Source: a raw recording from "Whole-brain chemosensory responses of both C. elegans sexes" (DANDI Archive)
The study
Adult C. elegans hermaphrodites and males (NeuroPAL strain with GCaMP6s in all neuronal nuclei) are held in a microfluidic chip while food, pheromone, odour, salt, osmotic and toxic cues flow past the nose in random order, each for 15 s followed by 45 s of buffer. It compares chemosensory responses across the brain between the sexes.

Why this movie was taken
It is one recording of many in that collection, not chosen for what it shows, and may be uneventful. One adult male (20220329_m8) lies folded in a U-shaped trap. Left panel: whole field, head on the right (nose up), tail on the left, mid-body out of view; green is GCaMP6s (brighter means more calcium), magenta a calcium-insensitive red marker of neuronal nuclei. Small specks along the body can be gut autofluorescence. Right panel: the same head enlarged 2x, GCaMP6s alone in gray. E. coli OP50 supernatant is delivered from 15.4 to 30.5 s, its first presentation in the recording, with buffer before and after. The clip has 160 frames over 59.77 s (about 0.38 s apart); left-panel pixels are 0.4 µm. Each frame is a maximum projection of 23 smoothed planes, so nuclei at different depths can overlap. Contrast is fixed; motion and bleaching are uncorrected. No neurons are labelled.

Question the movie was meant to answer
Does calcium in head or tail neuronal nuclei change in relation to the food stimulus, and if so, where and when?

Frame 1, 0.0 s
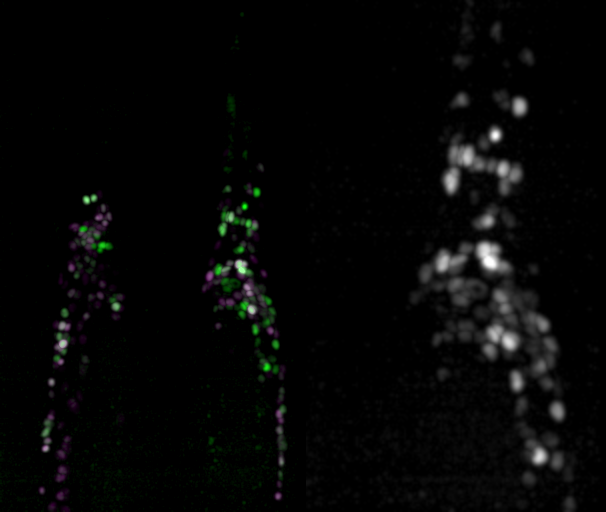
The system is a male's nervous system, seen as calcium in its neuronal nuclei. At the nose, amphid neurons expose ciliated endings to the flowing fluid; their nuclei lie well behind, mostly in the ganglia around the nerve ring, where their axons meet the interneurons and motor neurons that steer behaviour. The anterior cluster of nuclei, the sparse zone behind it and the dense group further back fit the anterior ganglion, the ring neuropil region and the lateral and ventral ganglia. A file of nuclei trailing from the head is probably the start of the ventral cord. The crowded tail fits the male's enlarged ganglia, which serve mainly mating and include ray and cloacal circuits.

When a neuron depolarizes, calcium enters and its nuclear GCaMP6s brightens, with a lag and slow decay. Bacterial supernatant carries a mix of food cues; in other work AWA responds to the addition of food odours and AWC fires on their removal, while ASEL can follow either change depending on the cue [PMC4577979 reports removal for benzaldehyde].

The worm is now in buffer, 15 s before food. Nuclei already differ greatly in GCaMP6s, both in head and tail, but expression level, resting calcium and overlapping depths all contribute, so this frame sets the baseline and cannot show which neurons are active.

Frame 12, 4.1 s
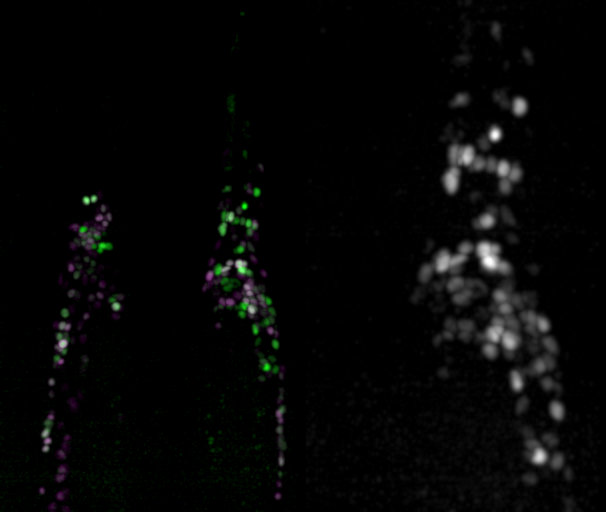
The male's nervous system is already active in buffer, while most nuclei, including the anterior ganglion, hold level. In the posterior head ganglia, the rear nucleus of a bright pair starts clearly brighter than its partner and loses about a fifth of its GCaMP6s signal in these four seconds. Two nuclei at the front of the bright group behind the nerve ring dim with it. Over the same time a small nucleus beside that group and some tail nuclei, one in the file and one in the group set apart, gain about 10 to 35%.

Opposite changes in interleaved neurons, from head to tail, point to a coordinated shift in circuit activity more than to bleaching, which only dims, or to a shift of the whole animal, which barely moves. In other work, command and motor neurons of immobilized worms alternate in this way without a stimulus, so the shift is probably a spontaneous change of circuit state.

Food is still about 11 s away. The baseline for judging it is therefore a moving one.

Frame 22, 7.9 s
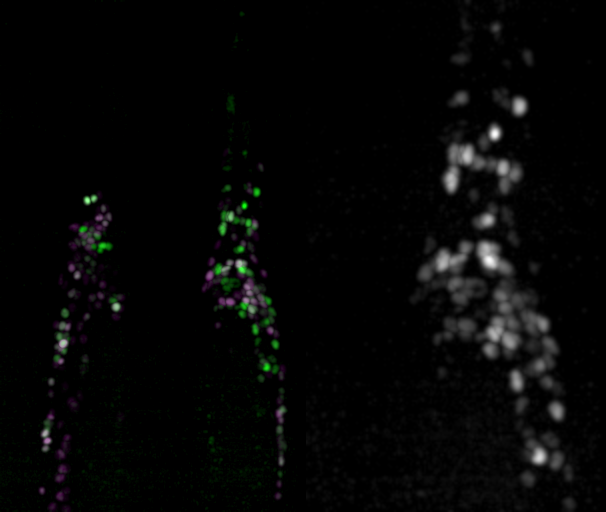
The male's neurons complete a switch of activity in buffer. The posterior head neuron that began brighter than its partner has lost about a third of its GCaMP6s since the start and is now slightly dimmer, and the front nuclei of the bright group behind the nerve ring are at a low too. A second set is near its peak: a nucleus just ahead of the posterior pair is almost twice as bright as at the start, and one in the tail group set apart from the main file is up by about a fifth. Most of the anterior ganglion and many tail nuclei do not take part.

Two sets moving oppositely over several seconds fit the alternating command and motor states known from immobilized worms, although none of these cells is identified, so which behaviour each set would drive is unknown.

Separately, a tail neuron toward the mid-body, dim until about 4 s, nearly doubles its GCaMP6s. All this precedes food by about 7.5 s, so similar swings later need not be food responses.

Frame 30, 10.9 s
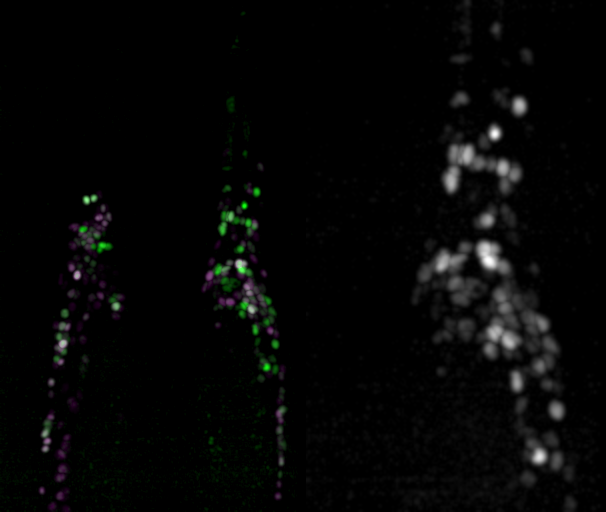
The male's circuits swing back toward their first state, still in buffer. The posterior head neuron regains calcium from about 9 to 10 s, reaching its partner's GCaMP6s level by 10.9 s, and the front nuclei behind the nerve ring recover with it. The opposing set, including the nucleus just ahead of the posterior pair and one in the set-apart tail group, begins to fall. The anterior ganglion stays level.

One tail neuron, a single nucleus toward the mid-body, follows its own course: it has brightened steadily since about 4 s and is now over three times its starting level. Its marker signal rises as well. That would normally suggest movement into focus, but in companion recordings this marker channel switches on and off with stimuli in single nuclei, so it seems to carry calcium too and cannot rule a calcium rise out. Movement is still possible for this cell. Since food has not arrived, its rise is spontaneous or driven by local tail circuits.

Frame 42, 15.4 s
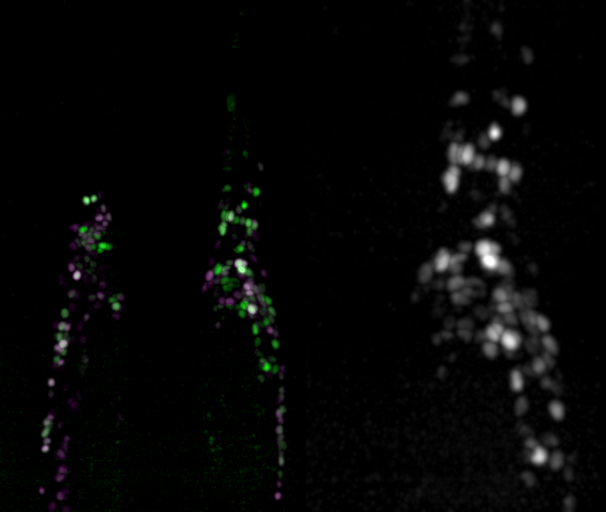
The male's head and tail circuits reach the peak of one activity state just as the valve switches to food. The posterior head neuron, rising since about 9 to 10 s, passes its partner and has been near a plateau, about 40% brighter, since about 14 s. The front nuclei of the bright group behind the nerve ring plateau with it. The opposing set declines: the small nucleus beside that group, the one just ahead of the posterior pair and one in the set-apart tail group all lose GCaMP6s. Neurons of the anterior ganglion and the posterior neuron's partner hold nearly steady.

This rise began in buffer, so food cannot have started it. It is most simply a slow, graded depolarization shared by a group of neurons, and any food response must be judged against that swing.

The tail neuron toward the mid-body is also at its highest, about four times its starting level, with a cause that remains uncertain. This frame marks stimulus onset and is too early to show a response.

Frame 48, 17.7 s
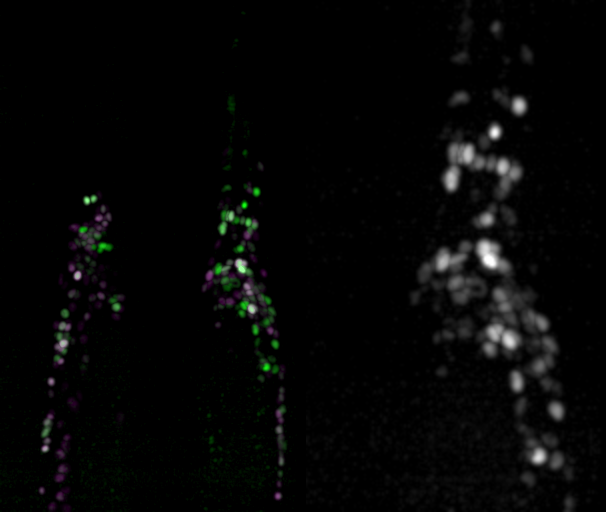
Food evokes a calcium response within about a second. A neuron just behind the anterior ganglion, nearly dark in buffer, begins to brighten at about 16.2 s, 0.8 s after the valve switched, and by 17.7 s its GCaMP6s has more than doubled. One or two nuclei in the middle of the ganglia behind the nerve ring follow from about 16.5 to 17 s. Their neighbours stay nearly level and in place, so a moving head cannot explain it. The delay leaves time for fluid to reach the nose and calcium to reach the nucleus, as expected of sensory neurons or their close partners. A nucleus farther back does the opposite and loses about a fifth of its GCaMP6s, perhaps through inhibition by food.

The marker signal rises several-fold in the same responding nuclei. A calcium-insensitive protein should not do that, and companion recordings show the same with other stimuli, so this channel apparently carries calcium, perhaps because the two channels were exchanged.

The posterior head neuron stays near its plateau, with no added step at food onset.

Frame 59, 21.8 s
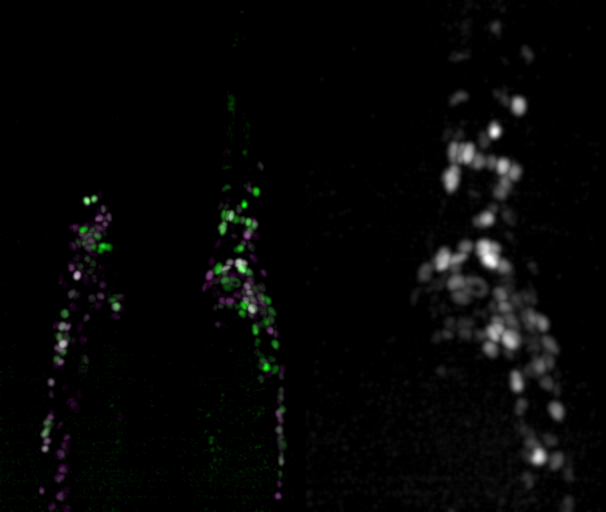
The food response peaks while the brain-wide state turns over. The neuron just behind the anterior ganglion climbs until about 21 s, to roughly four times its buffer GCaMP6s level. The responding nuclei in the middle of the ganglia behind the nerve ring peak sooner, at about 19 to 20 s, at up to nearly three times baseline, and are already fading although food still flows. Such fading fits adaptation. A few other head neurons keep losing calcium: one directly behind the brightest nucleus of the ring group, and two or three farther back. They are candidates for cells that food suppresses.

The posterior head neuron also loses GCaMP6s, from about 18 s, and nears its partner, which changes little. It had fallen in the same way in buffer, together with the same neighbours, so this decline fits the recurring circuit state. Food could have hastened it, but one coincidence cannot show that. Most of the anterior ganglion stays level.

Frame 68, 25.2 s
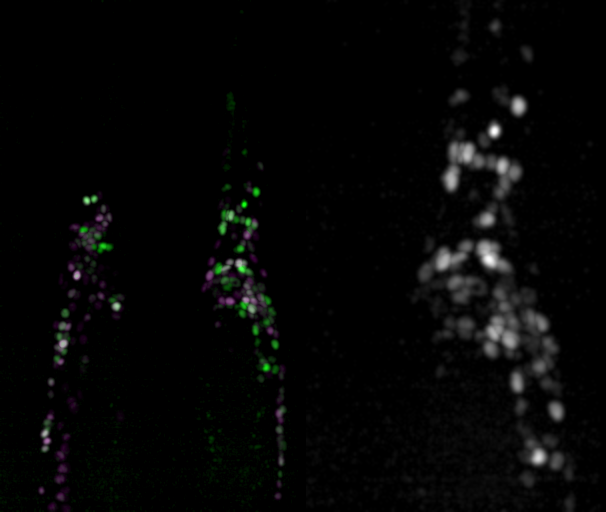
The male's brain is now in the opposite state, with the food response still running. The posterior head neuron falls just below its partner, and the front nucleus behind the nerve ring loses almost a fifth of its GCaMP6s. Meanwhile the set that had been low rises: the nucleus just ahead of the posterior pair nearly doubles, and one in the tail group set apart from the main file gains about a fifth. This exchange matches the one seen in buffer, so it fits slow, ongoing circuit dynamics, with any contribution from food unproven.

Almost 10 s into food, the neuron just behind the anterior ganglion remains about three times above its buffer level but has begun to decline, which fits adaptation to a constant cue. The middle nuclei behind the ring have faded further but stay raised. The neuron directly behind the brightest nucleus stays low, and a pair farther back keeps falling, as expected if food suppresses them, although the change of state may contribute to the pair.

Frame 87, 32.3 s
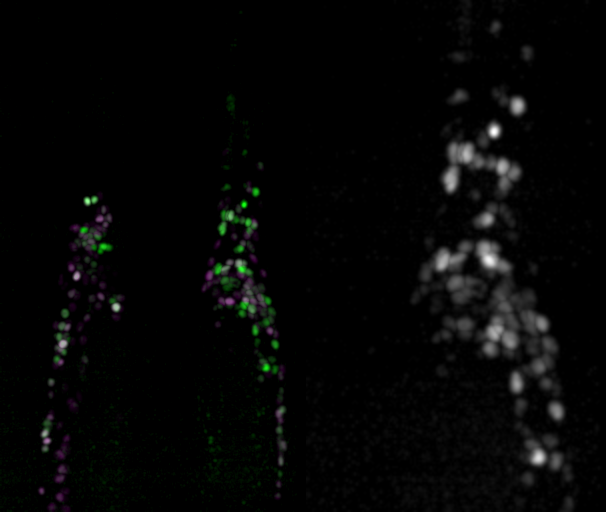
Food removal evokes a sharp off response. The neuron directly behind the brightest nucleus of the ring group had lost calcium during food; it jumps at about 31.6 s, 1.1 s after the switch to buffer, and by 32.3 s its GCaMP6s is several times higher. Suppression by the cue followed by a rise on its removal is the pattern of AWC in other work, where calcium increases within about 1 s of removal [PMC3426523]. AWC is thus a candidate, though position and time course do not identify the cell. A second food-suppressed neuron farther back also starts to recover at about 31.5 s.

The neuron just behind the anterior ganglion declines through late food and by 32.3 s is close to its buffer level. The middle nuclei behind the ring remain slightly raised.

The slow state has not switched: the posterior head neuron stays below its partner, while the opposing head and tail nuclei have passed their peak. The anterior ganglion is nearly level.

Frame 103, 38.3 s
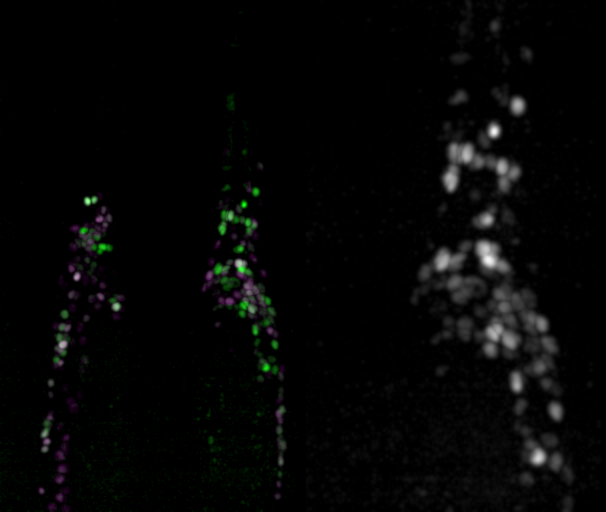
The off response persists in buffer. The neuron directly behind the brightest nucleus of the ring group climbs a little more and then holds a plateau, several times its level in food. The food-suppressed neuron farther back also recovers, its GCaMP6s more than doubling from its low in food, and the pair beside it recovers more slowly. In other work, off-type sensory neurons respond most strongly within about 15 s of bacteria being removed [PMC13661047], which fits this time course, though slower recoveries may be secondary. The neuron just behind the anterior ganglion returns to its buffer level by about 35 s, ending the on response.

Another change is only just starting: from about 37 s the front nucleus behind the nerve ring and the posterior head neuron turn upward together, having been low since mid-food. They swung together in buffer before food, so this is probably the state cycle again, though a delayed effect of removal is possible. The opposing nucleus in the set-apart tail group is losing signal, as it did at the earlier upswing.

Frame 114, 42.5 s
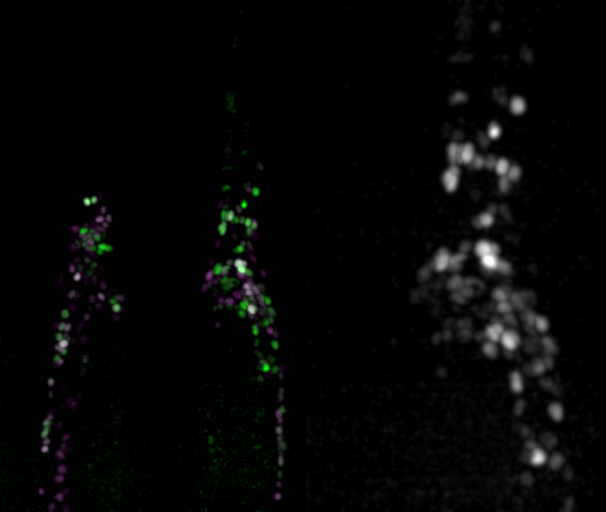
The first state returns abruptly, about 8 s after food. The posterior head neuron rises from about 38 s and by 42.5 s has nearly doubled its GCaMP6s and passed its partner, which stays level. The brightest neuron behind the nerve ring and its front neighbour rise with it, and so do several nuclei in the ventral cord and tail file. The opposing neurons fall: the nucleus just ahead of the posterior pair and one in the set-apart tail group lose about a fifth.

A change reaching head, cord and tail together, upward in some cells and downward in others, fits a shared motor command state, as seen in other work with immobilized worms. The same set rose once in buffer before food, so no cue is needed, although a delayed effect of removal remains possible: bacterial stimuli can act on command neurons over tens of seconds [PMC13661047].

The off neuron behind the brightest nucleus keeps its plateau, and most of the anterior ganglion holds steady.

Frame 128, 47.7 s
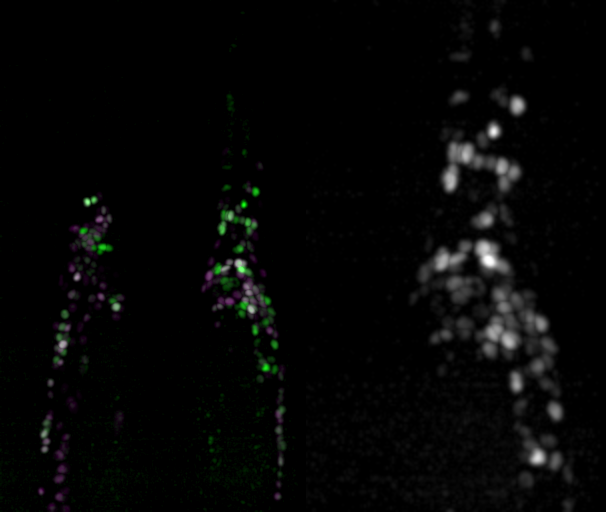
The shared state is turning over once more. The posterior head neuron peaks near 44 s and then fades to only slightly above its partner, and the front nuclei behind the nerve ring fall alongside it. From about 45 s the opposing set gains GCaMP6s: the small nucleus beside the ring group, the one just ahead of the posterior pair and one in the set-apart tail group. This is the third such turnover and, like the first, it occurs in buffer, so alternation needs no food cue, though so few cycles cannot establish a rhythm.

Some faint nuclei at the rear edge of the head ganglia roughly double their GCaMP6s from about 44 s. Their marker signal rises with it, but that channel appears to carry calcium, and nearby nuclei stay level, so a rise in these cells is more likely than a shift of the tissue. It comes about 14 s after food ended, with unknown cause.

A sharp one-frame spot beside the pair at 44.4 s is too brief for nuclear GCaMP6s. The off neuron slowly declines.

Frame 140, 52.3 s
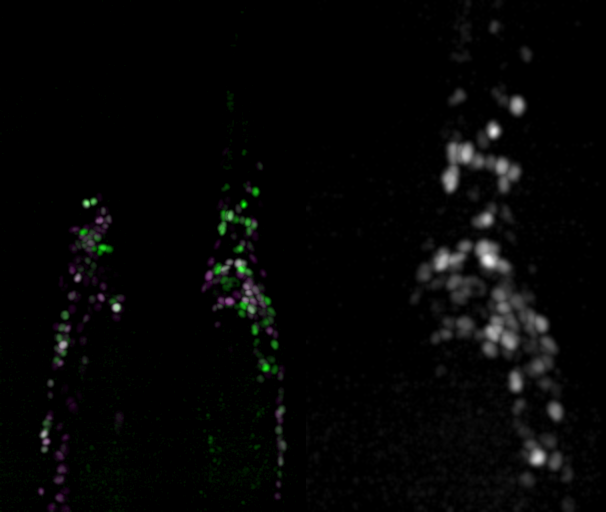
The opposing set now dominates. The posterior head neuron keeps losing GCaMP6s and by 52.3 s is just below its partner, which barely changes, and the front nucleus behind the nerve ring drops by about a fifth. Meanwhile the nucleus just ahead of the posterior pair and one in the set-apart tail group reach another peak. These two lie in head and tail yet rise and fall almost in step throughout, which points to a signal linking distant parts of the nervous system, such as ascending and descending interneurons, rather than to local events.

Because this exchange happens in plain buffer, food is not needed to end activity in the posterior neuron, which weakens the idea that food inhibition caused its fall during the stimulus. The slow fall fits calcium clearance after depolarization, lengthened by the sensor.

About 22 s after food, the off neuron has lost part of its gain, and the on neuron just behind the anterior ganglion stays at its buffer level. Most of the anterior ganglion is steady.

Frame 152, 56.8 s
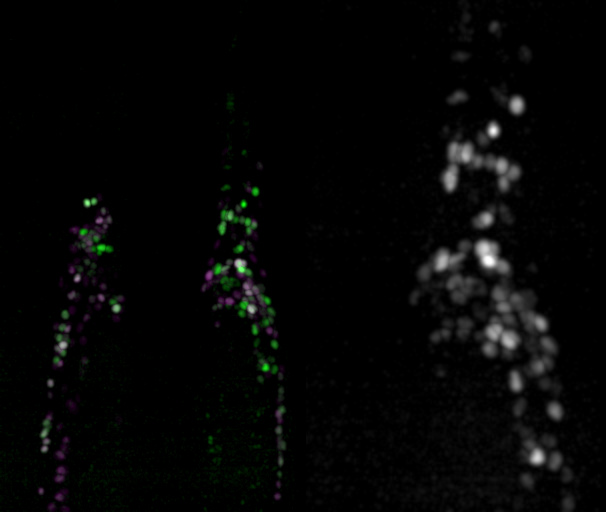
The male's circuits switch again, about 25 s after food ended. From about 55 s the posterior head neuron regains GCaMP6s and by 56.8 s is above its partner, while the front nuclei of the bright group behind the nerve ring rise with it, the leading one by more than a quarter. At the same time the opposing set falls: the small nucleus beside that group, the one just ahead of the posterior pair and one in the set-apart tail group. Its matching loss of marker signal does not imply a focus shift here, because it recurs with every switch and goes against the rise of other tail nuclei.

Upswings in the posterior neuron began near 9, 38 and 55 s, so the intervals are unequal and none starts with a cue. That fits a spontaneous, irregular alternation between circuit states. The longest low phase spans late food and early washout, so food may have prolonged it, but one trial cannot tell. The anterior ganglion stays mostly steady.

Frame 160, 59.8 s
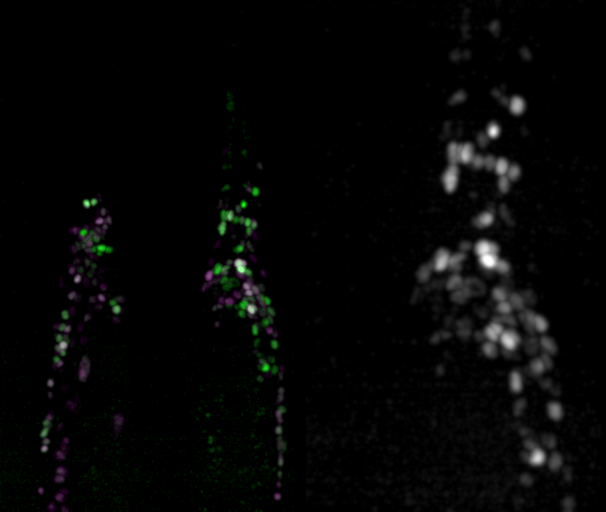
The male ends the minute back in the state that preceded food. The posterior head neuron's third rise is now clear, about 50% above its last low, and the front nuclei behind the nerve ring are high with it. The opposing nuclei of head and tail are low, as at 15 s.

Two broad patches near the tail brighten mainly in the marker channel; one has pulsed briefly several times, while the other appears only in the last frames. They are larger than nuclei, so non-neuronal cells or moving autofluorescent tissue are likelier than neurons.

Overall, two kinds of activity stand out. A few head neurons follow the food: one just behind the anterior ganglion and one or two behind the nerve ring switch on within about a second, and one behind the brightest nucleus is suppressed and then fires on removal. A larger set, spread over head, ventral cord and tail, alternates slowly between two states, starting before food. The tail shows no clear food response. Identifying the cells and repeating the food pulse would test both.

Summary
In the male's nervous system, sensory neurons sample the fluid at the nose and pass signals to nerve-ring circuits; depolarization admits calcium, which brightens nuclear GCaMP6s with a lag. Two kinds of activity appear. First, a few head neurons follow the food (15.4 to 30.5 s). One just behind the anterior ganglion switches on at about 16.2 s, reaches roughly four times its buffer level by 21 s, fades during food and is back to baseline by about 35 s. One or two nuclei behind the nerve ring rise from about 16.5 to 17 s and adapt faster. A neuron directly behind the brightest ring-group nucleus loses calcium in food and jumps several-fold from about 31.6 s, after removal. Second, a larger set in head, ventral cord and tail alternates slowly between two states. The rear nucleus of the posterior head pair is high at 0, 14 to 18, 42 to 44 and 60 s, and low near 8, 25 to 37 and 53 s, while others, including one in the set-apart tail group, do the reverse. This began before food, so it is probably spontaneous. The anterior ganglion stayed mostly level.

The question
Yes, in the head. Calcium rises within about 1 s of food in a neuron just behind the anterior ganglion and in one or two behind the nerve ring, falls during food in several others, and rises about 1 s after removal in one off-type neuron, a pattern like AWC's in other work [PMC3426523]. Neighbouring nuclei do not change with them, which argues against motion. The tail shows no clear food-locked change; its swings accompany the slow head states. A caution: the signal described as calcium-insensitive changes even more strongly in the same nuclei, and in companion recordings it also follows stimuli in single nuclei. It appears to carry calcium, perhaps because the two channels were exchanged, so it cannot serve as a motion reference here. One trial and unidentified cells limit the answer.

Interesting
1. The on and off neurons mark opposite edges of the food pulse, so the head reports both arrival and loss of food. Confidence in the responses is high, in cell identity low (AWC is only a candidate for the off cell). Test: NeuroPAL identification and repeated pulses, with buffer-to-buffer switches as control.

2. Head, cord and tail neurons swing together, with an opposing set in antiphase (a head and a tail nucleus correlate at about 0.9). They may share a motor command state. The longest low phase of the posterior neuron, from about 25 to 38 s, spans late food and washout, so food may prolong it. Confidence is moderate in the shared state and low in a food effect. Test: compare state durations across many food and buffer periods.

3. A tail neuron toward the mid-body brightens about fourfold between 4 and 15 s, before food, then fades slowly. This could be a sustained state in male tail circuits, or movement into the imaged depth. Confidence in calcium is low to moderate. Test: follow it in single planes after confirming which channel is GCaMP6s.

